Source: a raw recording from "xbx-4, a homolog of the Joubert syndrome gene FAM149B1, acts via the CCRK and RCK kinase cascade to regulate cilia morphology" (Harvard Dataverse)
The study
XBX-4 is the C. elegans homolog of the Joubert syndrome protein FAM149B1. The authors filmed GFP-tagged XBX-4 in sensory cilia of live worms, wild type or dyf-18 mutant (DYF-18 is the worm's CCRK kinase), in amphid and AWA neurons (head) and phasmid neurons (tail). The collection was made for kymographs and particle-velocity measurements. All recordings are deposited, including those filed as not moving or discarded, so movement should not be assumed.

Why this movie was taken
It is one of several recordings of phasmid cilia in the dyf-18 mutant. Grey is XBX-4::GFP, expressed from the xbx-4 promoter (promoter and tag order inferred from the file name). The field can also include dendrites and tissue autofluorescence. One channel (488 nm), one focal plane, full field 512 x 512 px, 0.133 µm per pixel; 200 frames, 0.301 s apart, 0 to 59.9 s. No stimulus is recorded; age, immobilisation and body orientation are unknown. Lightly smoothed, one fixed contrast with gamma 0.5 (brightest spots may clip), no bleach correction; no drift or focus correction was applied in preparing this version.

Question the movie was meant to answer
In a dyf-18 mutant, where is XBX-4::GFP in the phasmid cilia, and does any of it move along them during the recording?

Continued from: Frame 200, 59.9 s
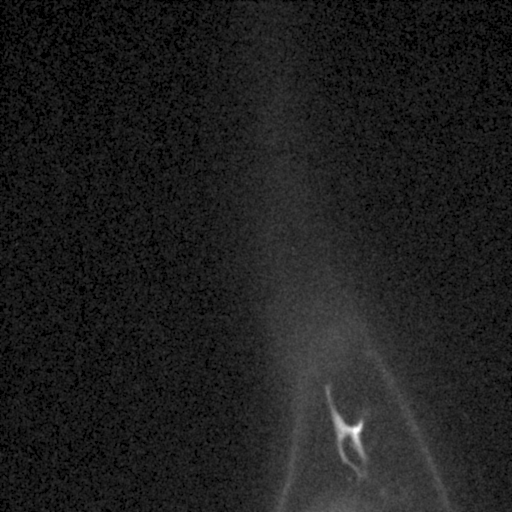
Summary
Phasmid neurons PHA and PHB end in sensory cilia, where IFT trains normally carry cargo out and back. In this dyf-18 mutant, XBX-4::GFP fills a small set of joined processes: a tapered arm about 6 µm long, a bright bridge with a short stub, and two thinner arms that converge on the other side. The arm points toward the tail spike. Wild-type and other dyf-18 recordings of this set show the same order of bright swelling, then tapering process, so the arm is probably a cilium and the bridge the ciliary base region.

From 0.0 to 59.9 s the protein kept this layout, and the stub and bridge stayed richest. The signal fell substantially: the tapered arm's middle lost more than half, its outer part about a third, and the clipped stub hides its own loss. The surrounding tissue dimmed too, which fits bleaching. The last stretch of the arm below the stub faded steadily and did not return; late broadening of that arm shows a slow loss of focus. Small specks near the processes were stationary throughout. Most visible XBX-4 is therefore a standing pool; exchange of molecules within it remains possible.

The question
The movie answers partly. XBX-4::GFP is concentrated at the bridge and stub and runs almost continuously into the arms; 0.0, 30.4 and 59.9 s show this clearly. Without a base marker, its presence inside the axonemal part is probable, not shown. A bright base region also occurs in both wild-type recordings, so it is not a mutant effect in itself.

No particle can be followed along the processes. Single particles about 15–20% as bright as the outer arm's signal should have stood out in a position–time plot of the tapered arm, and none did. Pooling all 200 frames gives a weak base-to-tip bias there at about 0.5–0.7 µm/s, close to what focus flicker could produce. Transport is therefore neither shown nor excluded here. The mutation does not abolish it: two other dyf-18 recordings show base-to-tip movement of XBX-4 at about 0.15–0.3 µm/s, and one wild-type recording shows it at about 1 µm/s. Too few worms were compared to say that the mutant is slower.

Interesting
1. *XBX-4 forms a continuous bridge between two processes (all frames).* It could be two swollen ciliary bases touching or overlapping in projection, or one branched ending. The bridge signal is certain, its cause is not. A focal series with a membrane marker and separate PHA and PHB labels would tell.

2. *The two sides end unequally: a long tapered arm and a short stub with faint haze beyond it.* Averages show the haze throughout, continuing the stub's line for about 2 µm, some 45° away from the arm; in a wild-type recording with both cilia in view, they run close together. The second cilium may leave the focal plane, or be short or misdirected. I favour focus, with low to moderate confidence. Three-dimensional imaging of axoneme and base markers in mutant and wild type would test this.

3. *XBX-4 grades along the tapered arm without a visible gap near the bridge, and the outer gradient flattens by 60 s.* The gradient could reflect thinning of the process or binding near a base, and blur could hide a gap at the transition zone. The flattening could come from uneven bleaching, tilt or exchange. A volume marker and a transition-zone marker would separate the first pair, and photobleaching recovery would measure exchange.

